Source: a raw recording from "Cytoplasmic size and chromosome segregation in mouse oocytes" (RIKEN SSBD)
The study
Mouse oocytes have an unusually large cytoplasm, and their spindle forms without centrosomes. The authors artificially halve or double the cytoplasm, film controls alongside, and test whether cytoplasmic size affects the spindle and chromosome segregation in meiosis I.

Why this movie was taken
It is one of many oocytes recorded for this comparison; the file name suggests it belongs with Figure 1C. Whether this oocyte is halved, doubled or control was not recorded, nor was the stage at the first frame. Left panel: confocal fluorescence, a maximum projection of 11 planes 4 µm apart, so depth is lost. No markers are named; green (EGFP) is probably spindle microtubules and magenta (mCherry) probably chromosomes, both inferred. Right panel: transmitted light, middle plane only. 0.119 µm per pixel, field 53 µm, so the whole oocyte may not be in view. 162 frames, about 5.17 min apart, 0 to 831.9 min; 34 are missing and black. Jumps of the whole field are probably the microscope re-centring. Smoothed, gamma 0.8, fixed contrast per channel, so a weak channel may show mostly background; bleaching is uncorrected. No treatment is stated during filming.

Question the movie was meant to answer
How do the spindle and chromosomes of this oocyte behave during meiosis I, for comparison between oocytes of different cytoplasmic size?

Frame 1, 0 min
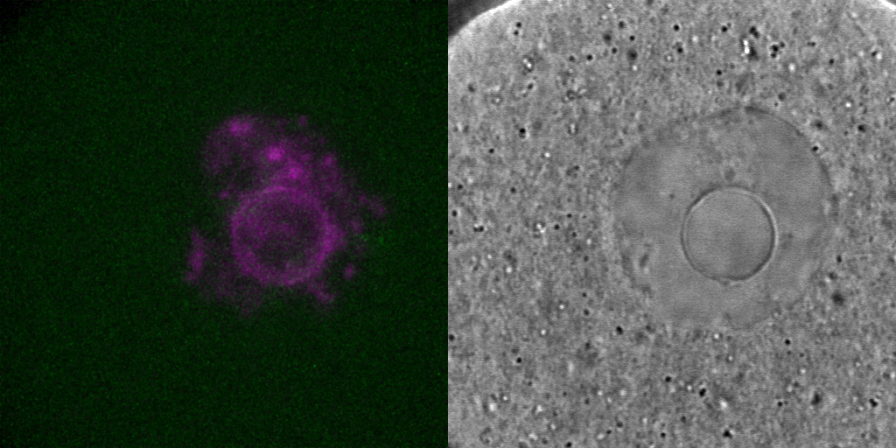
This is a fully grown mouse oocyte still in prophase I arrest, with its nucleus, the germinal vesicle, intact. The nucleus stands out as a smooth sphere about 25 µm wide, cleared of the granular organelles around it, and holds one round nucleolus about 11 µm across. The probable chromosome marker rings that nucleolus, with brighter clumps and threads elsewhere in the nucleus. Chromatin is therefore still largely decondensed and gathered around the nucleolus, the "surrounded nucleolus" arrangement that in other work marks transcriptionally quiet, meiotically competent oocytes (PMC8082495). The clumps may be chromocentres or early condensing bivalents.

The probable microtubule marker is partly excluded from the nucleus and forms only faint patches over and around it, about a third above background. These are probably perinuclear microtubules or organising centres; no spindle is detectable, as expected before nuclear breakdown.

In mouse oocytes generally, Cdk1 activation dissolves the envelope, and many acentriolar organising centres and chromosome-driven nucleation build a microtubule ball that becomes bipolar. Bivalents then align, the spindle migrates to the cortex through actin, and anaphase I expels a small polar body.

The experiment asks whether cytoplasmic volume, by setting the supply and dilution of nuclear and cytoplasmic factors, alters spindle assembly and segregation fidelity. Only part of this cell's edge is in view, so its size class cannot be judged.

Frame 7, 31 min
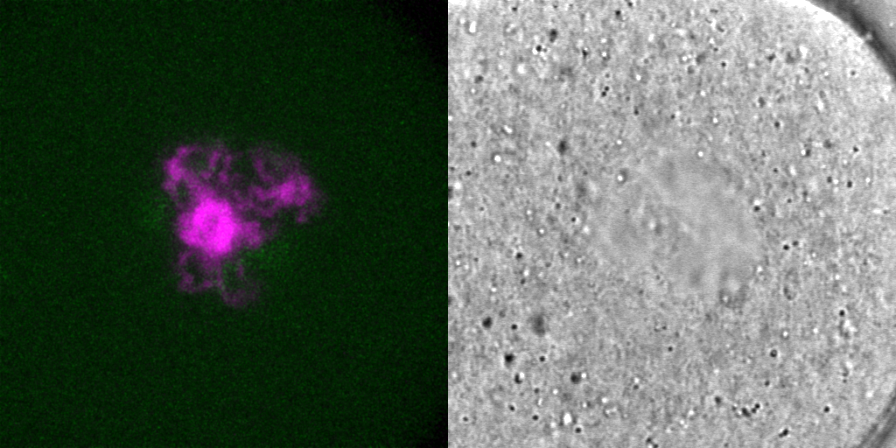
The oocyte has undergone germinal vesicle breakdown, resuming meiosis I. The nucleus and nucleolus were still intact at 21 min; by 31 min the smooth nuclear boundary and the round nucleolus are gone, leaving an irregular clear patch about 18 µm across that granular organelles have begun to enter. Dissolution therefore took at most about 10 min, consistent with switch-like Cdk1 activation, known from other work to phosphorylate lamins and pores and disassemble the nucleolus.

The chromatin ring, steady in size until 21 min, has collapsed into a dense mass roughly 7 µm wide, with looped threads extending from it. Its strong brightening at fixed contrast suggests compaction, and the threads are probably condensing bivalents not yet individually resolved. Losing the nucleolus probably let its chromatin shell fall inward.

Two elongated patches of the probable microtubule marker flank the chromatin at the edges of the former nucleus, about 1.5 times background. A fainter streak already lay over the nucleus at 21 min, so these are probably perinuclear organising centres starting to nucleate microtubules.

Because breakdown came so soon, this oocyte was probably already leaving prophase arrest at 0 min.

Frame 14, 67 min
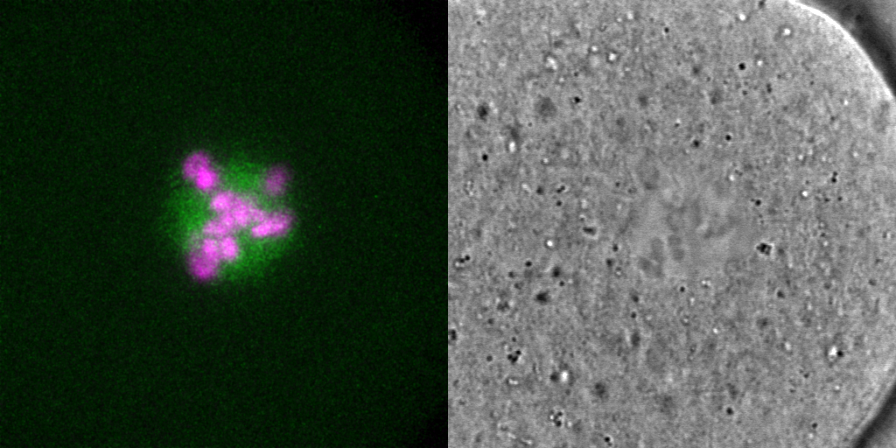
The oocyte has begun building its spindle, while its chromatin has condensed into short, thick bodies that are probably bivalents. The two processes ran together: as the looped threads shortened and thickened by 36 min and gave stubby rods by 41 min, the probable microtubule marker beside them rose from about 1.5 times background at 31 min to 2 times at 41 min. By 47 min it forms a crescent along one side of the chromosome cluster at nearly 3 times background, and by 67 min, after a short unrecorded gap, a diffuse ball about 15 µm across at 5 times background. Assembly was therefore under way within about 15-25 min of nuclear breakdown.

The ball shows no poles or distinct organising centres, and surrounds the chromosomes. The early patches suggest that organising centres start assembly; in other work RanGTP around chromatin also promotes nucleation. The dense perinucleolar mass has opened into a central cluster with several chromosomes near the ball's surface; growing microtubules and chromosome-bound kinesins probably help spread them, as known elsewhere. They are not yet aligned.

Organelles have closed in around the former nuclear region, leaving a smaller clear zone that the young spindle probably now occupies.

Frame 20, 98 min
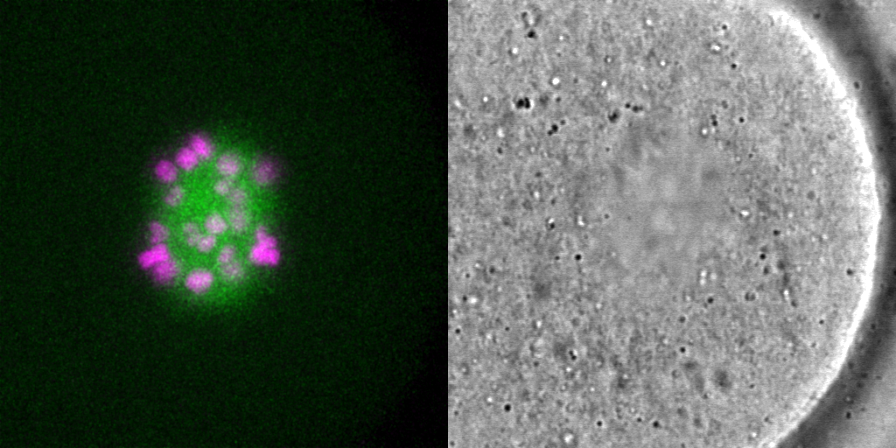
The oocyte's microtubule ball is enlarging and spreading the bivalents out of their central cluster. The clump was still compact at 72 min, had opened by 83 min and continued to disperse until 98 min. Close to twenty bodies can now be distinguished, near the 20 bivalents of a mouse oocyte, though some overlap. Many lie around the ball's rim; those that look central may sit on its upper or lower surface, since depth is lost. In other work, growing microtubules and chromokinesins push bivalents outward this way, before they gather into an equatorial belt.

The probable microtubule marker has brightened, suggesting more polymer, and the ball has lengthened from about 15 to 21 µm while widening little. This may be the start of bipolarisation, but no focused poles or belt are visible, and chromosomes still reach both ends. The organelle-poor zone has grown with the spindle, supporting the idea that the spindle occupies it. The ball's centre lies about 27 µm from the nearest visible cortex, roughly 2 µm closer than at 72 min. That shift is too small to tell migration from drift or rolling of the cell.

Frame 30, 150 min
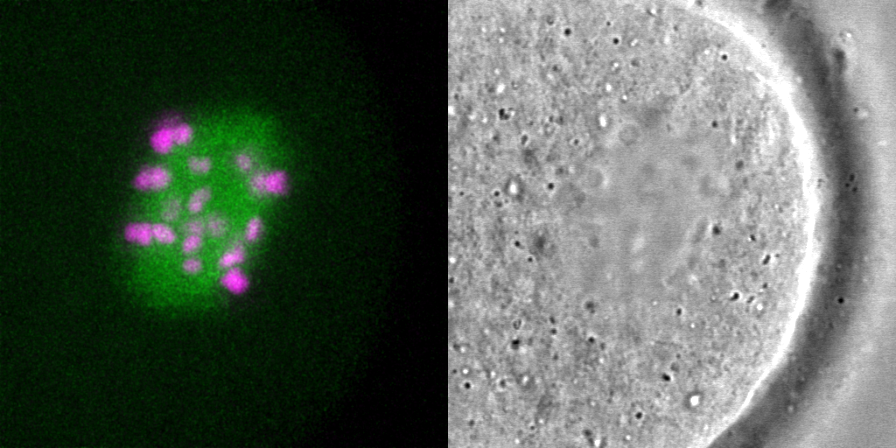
The oocyte's microtubule ball is becoming a bipolar, barrel-shaped spindle, and its bivalents are gathering into an equatorial belt. The spindle lengthens from about 21 to 24-25 µm by 114 min and to about 27 µm by 150 min, while its width grows less, from about 15.5 to 18 µm. This supports the earlier suggestion that elongation marked the start of bipolarisation. Broad caps of the probable microtubule marker now extend beyond the chromosomes at both ends, and the poles are blunt, as expected without centrosomes. In other work, kinesin-5 drives this elongation by sliding antiparallel microtubules and sorting organising centres to opposite ends.

The bivalents have left the ends but still spread over roughly the middle 14-15 µm, many along the sides, so this is a loose prometaphase belt rather than a metaphase plate. Kinetochore attachments probably remain immature.

The spindle centre is now about 21 µm from the visible cortex, down from about 27 µm at 98 min. The approach is gradual, near 0.1 µm per minute, while the curvature of the visible cortex stays the same, which favours movement within the cell over a single focal shift. Rolling of the cell could still contribute to this projected distance.

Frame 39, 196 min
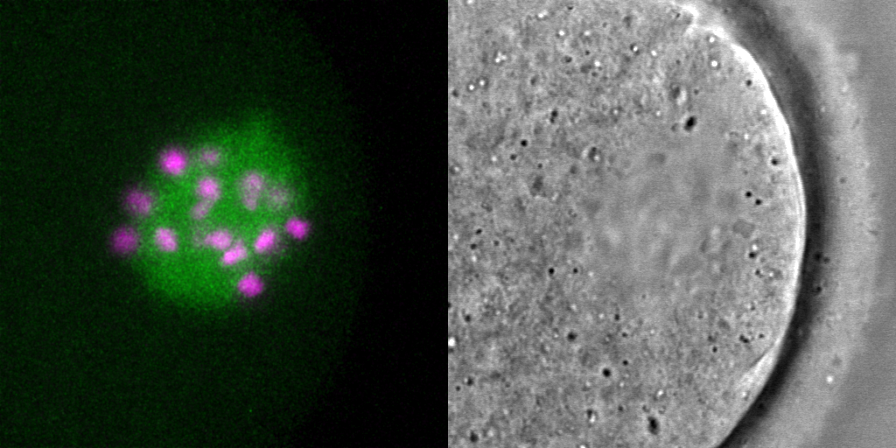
The oocyte's spindle is still in prometaphase and is edging toward the cortex, its bivalents not yet on a plate. The spindle centre now lies about 16-17 µm from the nearest visible cortex. The approach from about 21 µm at 150 min continues at the earlier pace of roughly 0.1 µm per minute, which favours real early migration over a single focal shift. In other work, actin drives this movement.

The nearby cortex also remodels: an indentation appears by 165 min and persists, and a second fold is visible by 196 min, leaving a gently bulging stretch facing the spindle. Chromosome-derived RanGTP may be altering cortical actin there, as known elsewhere, but mechanical deformation of the cell could also produce folds.

The spindle reaches nearly 29 µm at 176 min, then looks shorter and rounder, about 25 by 19 µm. Tilting out of the plane could explain this without loss of bipolarity. Bivalents keep shifting and form a partial belt at 176 min, but spread again over about 14-16 µm, so attachments are probably still being corrected.

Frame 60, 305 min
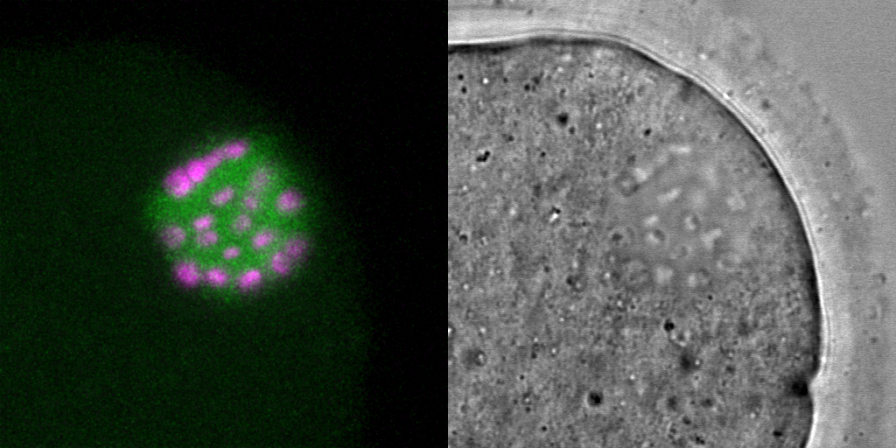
The oocyte has probably aligned its bivalents on a metaphase-like plate, with the spindle turned end-on to the viewer. Its outline shrinks to a circle about 19 µm wide, without losing marker brightness, and roughly twenty bodies spread evenly across it. By 289 min many are sharp together in the single transmitted plane, some as pairs or rings, as expected if they share one level; bivalents coating a ball would mostly lie out of focus. Tilt therefore probably explains much of the spread I called prometaphase at 196 min. Whether the spindle turned or the whole cell rolled is unclear.

The row of bivalents merging along one side by 305 min may reflect slight tilting or local crowding, not segregation.

The spindle centre is about 13 µm from the visible cortex, down from 16 µm, so the approach is slow. This cortex faces the spindle's side, and movement toward a cortex above or below would be hidden. One fold is no longer visible, whereas the other notch persists.

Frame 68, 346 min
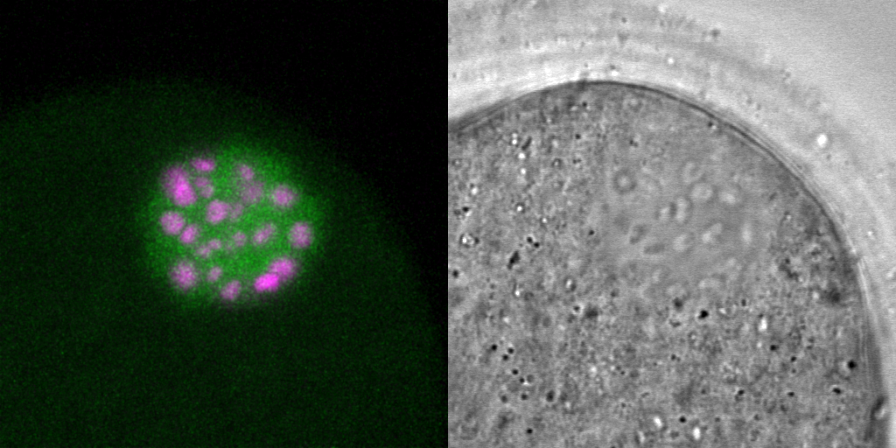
The oocyte is holding its spindle in a metaphase-like state, with no sign of anaphase about 315 min after nuclear breakdown. Roughly twenty bodies still spread across a nearly end-on disc about 20-22 µm wide, and no sister group has separated. In other work, the spindle checkpoint and slow maturation of kinetochore fibres delay anaphase I for many hours, which probably explains this wait.

The row of bivalents at one edge loosens between 310 and 331 min, while neighbours at the opposite edge crowd together. Such reversible regrouping supports slight rocking of the spindle or small bivalent movements. At 305 min the disc was only about 19 µm across, close to the 18-19 µm width the barrel had reached in side view by 176 min, so little broadening is needed to explain the end-on view. Its slight elongation by 346 min, with caps of the probable microtubule marker starting to show, suggests that some tilt is returning; full alignment remains unproven.

The spindle stays about 13 µm from the visible cortex, so approach toward this side has stalled. That cortex rounds out, losing its flattened stretch by 341 min, though its doubled edge suggests a changed focal level.

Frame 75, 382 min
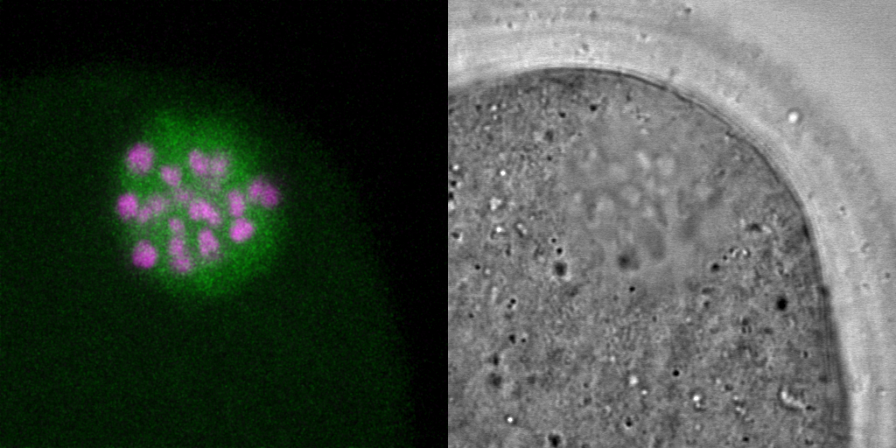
The oocyte's spindle is tilting out of its end-on view while remaining in a metaphase-like state, about 350 min after nuclear breakdown. The probable microtubule marker, which formed a near-circle at 346 min, projects beyond the bivalents on two opposite sides from 357 min and most clearly at 372 min, when its outline is about 23 µm long. Across that axis the bivalents still span about 20 µm, but along it they narrow from about 17 to 14-16 µm. Their loss of shared sharpness in the single transmitted plane also fits a tilting plate.

This supports a bipolar spindle with a broad, loosely aligned plate, although spindle elongation or further congression could contribute. Several outer bivalents sit at or just outside the microtubule mass, as expected if they ride on its surface.

Bivalents regroup within the plate, but no two sets separate. The spindle stays about 13 µm from the visible cortex, so the rotation, whether of spindle or whole cell, brings no measurable approach toward that side.

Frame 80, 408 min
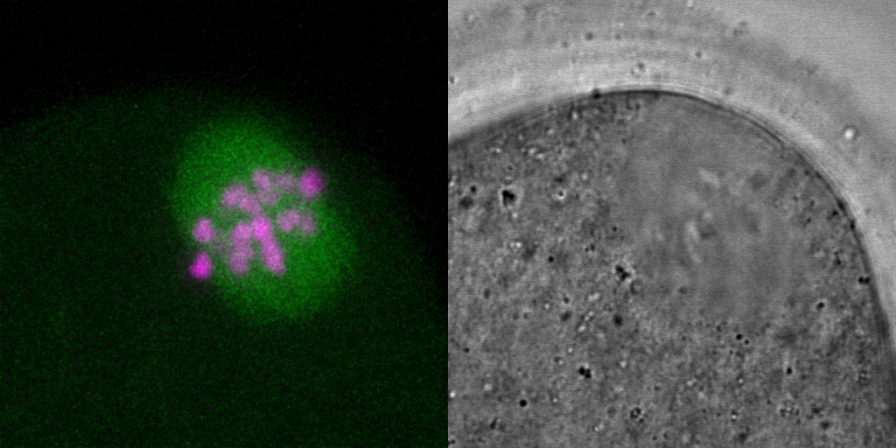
The oocyte's spindle is swinging into side view, confirming that it is bipolar. The probable microtubule marker extends in broad, chromosome-free caps on either side of the bivalents, and the spindle measures about 26 µm long by 18 µm wide. This supports the view that the rounder outlines between came mainly from tilt, not lost bipolarity, although the spindle is still about 3 µm shorter than at 176 min, through remaining tilt or real shortening. The turn is uneven: the spindle looks rounder again at 393 min, then the largest change comes between 403 and 408 min. Such a rapid swing argues for rotation of spindle or cell rather than regrowth.

The bivalents form a belt about 18 µm across but still 10-12 µm deep along the axis. Residual tilt could inflate that depth; otherwise alignment is incomplete and "metaphase-like" was too strong. Two bivalents lie at the spindle's outer edge, and no sets separate.

The spindle centre remains about 13 µm from the visible cortex, but one end now projects within roughly 3-4 µm of it. This could reflect reorientation before polar migration, though the projection hides depth.

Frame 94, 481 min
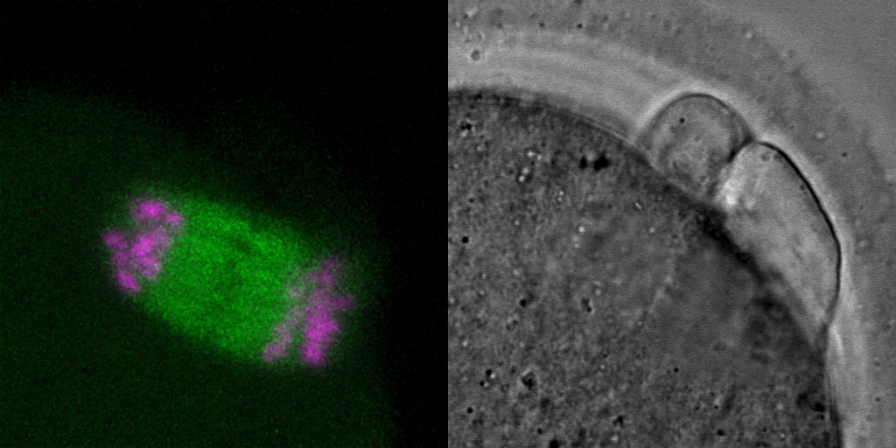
The oocyte has entered anaphase I, separated its homologous chromosomes and begun to turn one end of its spindle away from the cortex. By 444 min the belt had become a plate about 7 µm deep, through reduced tilt, final congression or both. It spread again to about 9 µm by 465 min, with one bivalent 3-4 µm off the plate, perhaps through oscillation or slight tilt.

At 475 min two sets lie about 15 µm apart, so anaphase began between 465 and 475 min, about 7.2-7.6 h after nuclear breakdown, probably once APC/C activated separase to cleave arm cohesin. By 481 min they are 21-22 µm apart, and the probable microtubule marker brightens between them as a central spindle. No chromosome is left in the midzone, but several of the cortical set trail by a few micrometres. The two sets carry similar chromosome signal, although equal segregation cannot be counted.

At 475 min the spindle still lay along the cortex, which had furrowed over the midzone and bulged over each set. By 481 min the bulges are unequal: the set on the smaller bulge's side has sunk to about 12 µm, while the other stays about 3 µm beneath the cortex. In activated mouse eggs at anaphase II, RhoA-driven furrowing and Ran/Cdc42-dependent attraction of both sets to the cortex make this arrangement unstable, and one set is drawn inside (PMC8448345). Similar symmetry breaking probably acts here. Polar body extrusion is not yet established.

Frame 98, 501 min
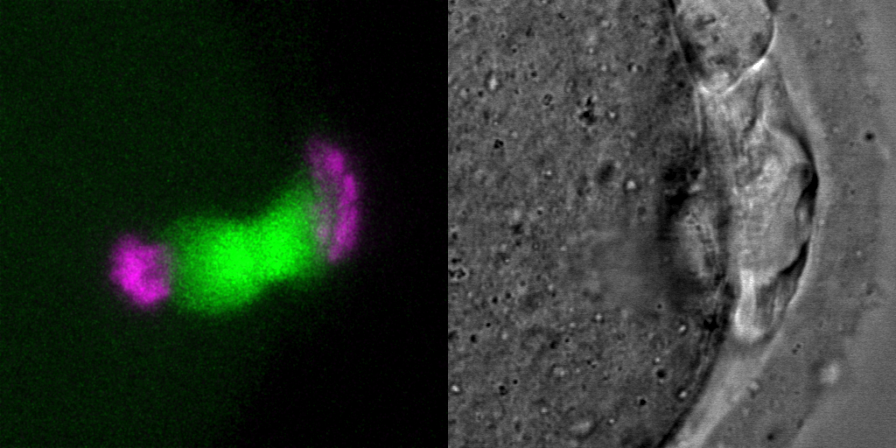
The oocyte is extruding its first polar body and has begun cytokinesis. By 491 min the cortical chromosome set has entered the larger bulge, while the inner set stays in the oocyte. Separation rises from about 22 to 25 µm by 491 min and then pauses while the furrow closes. The central spindle pinches from about 15 to 12, 10 and 8 µm at successive recorded frames, with the waist at the bulge's base. A contractile ring, probably RhoA-driven actomyosin, is squeezing it and bundling its microtubules, hence the stronger marker there.

The spindle turns from oblique to nearly perpendicular to the cortex, completing the swing begun at 481 min, then bends at the waist, perhaps from uneven ingression or cell rolling. This turn commits one set to the polar body.

The oocyte's set compacts into a tight mass; the polar body's forms a curved sheet about 15 µm wide, still fringed. No chromosome is visible in the midzone. Microtubules still span the waist, so abscission is incomplete. The smaller bulge rounds up without visible chromosomes. In anaphase II, the protrusion over the internalised set collapses late in spindle rotation (PMC8448345); this one has not yet done so.

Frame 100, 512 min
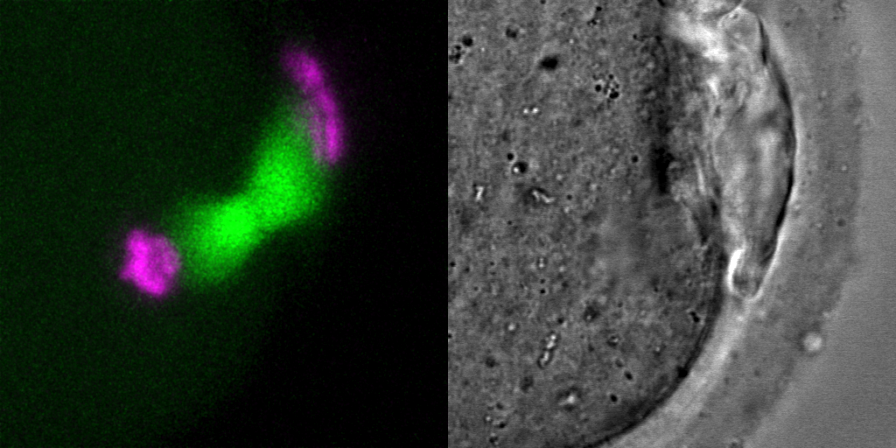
The oocyte's cytokinetic furrow is still closing around the central spindle, whose waist narrows from about 7-8 µm to roughly 5-6 µm by 512 min. Microtubules still bridge it, densest just on the oocyte's side. This suggests overlapping bundles being squeezed toward a midbody, but none has formed and abscission is incomplete.

The chromosome sets move from about 24-25 to 27 µm apart, mostly after 506 min, so elongation resumes after its pause. Most of the gain lies in the polar body half, which stretches and swings sideways, sharpening the bend. Its chromosomes shift along the flattened polar body, perhaps because the zona confines it, while cell rotation may also turn the spindle.

The polar body's set now looks like a thinner sheet still about 15 µm wide, perhaps seen more edge-on. The oocyte's set stays 7-8 µm wide with a dimmer centre, so it may be a ring rather than a solid mass. No chromosome is visible at the waist.

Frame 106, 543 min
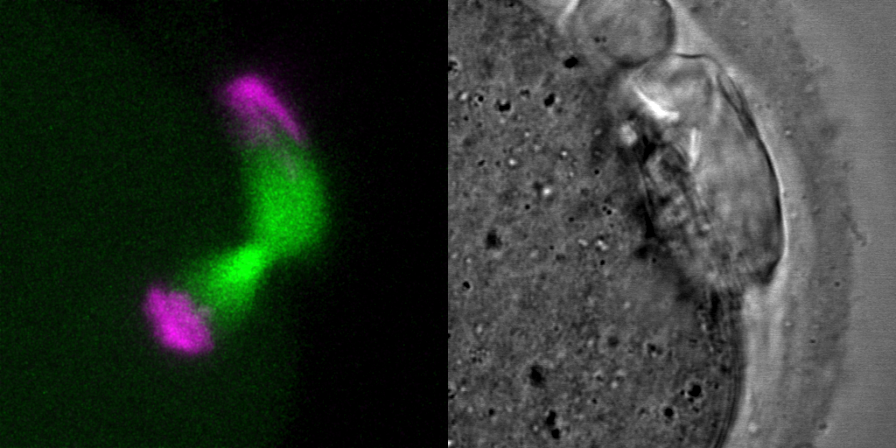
The oocyte is tightening the bridge to its polar body as cytokinesis slows. The central spindle's waist narrows only from about 5 to 3-4 µm by 532-537 min, then holds, much slower than the earlier ingression. The probable microtubule marker sharpens into a bright wedge just on the oocyte's side, which probably reflects bundles compacted toward a midbody, but microtubules still cross, so abscission is incomplete.

The chromosome sets stay about 27 µm apart, so separation has levelled off. The bend increases from roughly 35° to 55° as the polar body half curves along its cell, with chromosomes at the end opposite the bridge. The polar body rounds from a thin crescent into an ovoid, possibly partly through rolling or refocusing.

The oocyte's set becomes an oblong plate, weakening my ring idea. The polar body's sheet shortens to about 12 µm, with a faint streak trailing into the microtubules; overlap, a chromosome arm or a lagging chromosome could explain it. No new spindle surrounds the oocyte's chromosomes yet.

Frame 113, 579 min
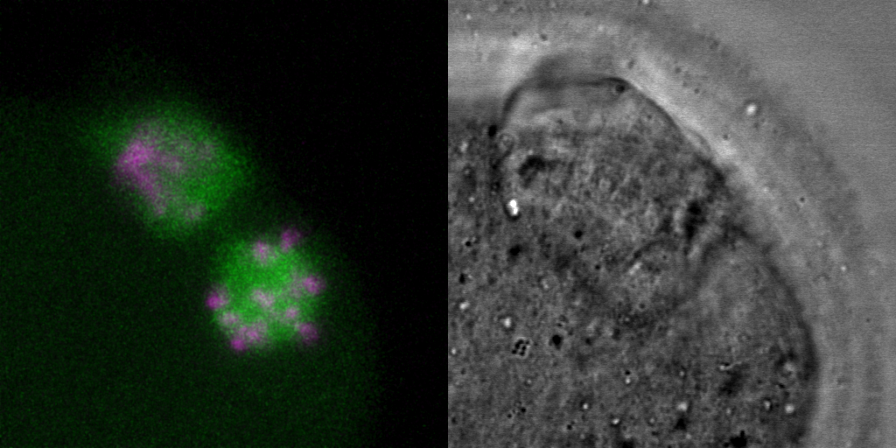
The oocyte has passed directly from anaphase I into meiosis II, dismantling its central spindle and starting a new one around its retained chromosomes. The bridge first tightened from 3-4 to 2-3 µm by 558 min; by 574 min its bright microtubule bundle was gone. Abscission may be finished, but the membrane cannot be resolved here.

The retained set loosened at 553 min and opened into a lobed ring at 558 min. By 574 min separate bodies, probably dyads, lay across and around a microtubule ball about 13 µm wide, with no poles or plate. They stayed condensed without a visible nucleus, consistent with Cdk1 rising again while, in other work, Mos-MAPK prevents interphase. About a dozen are distinguishable, but overlap prevents a ploidy count.

The polar body's chromatin became dimmer and patchier within diffuse microtubules, through dispersal, decondensation or greater depth. The sets, 29 µm apart at 558 min, now project only about 20 µm apart, probably partly because the cell rolled, since the polar body now overlaps the oocyte.

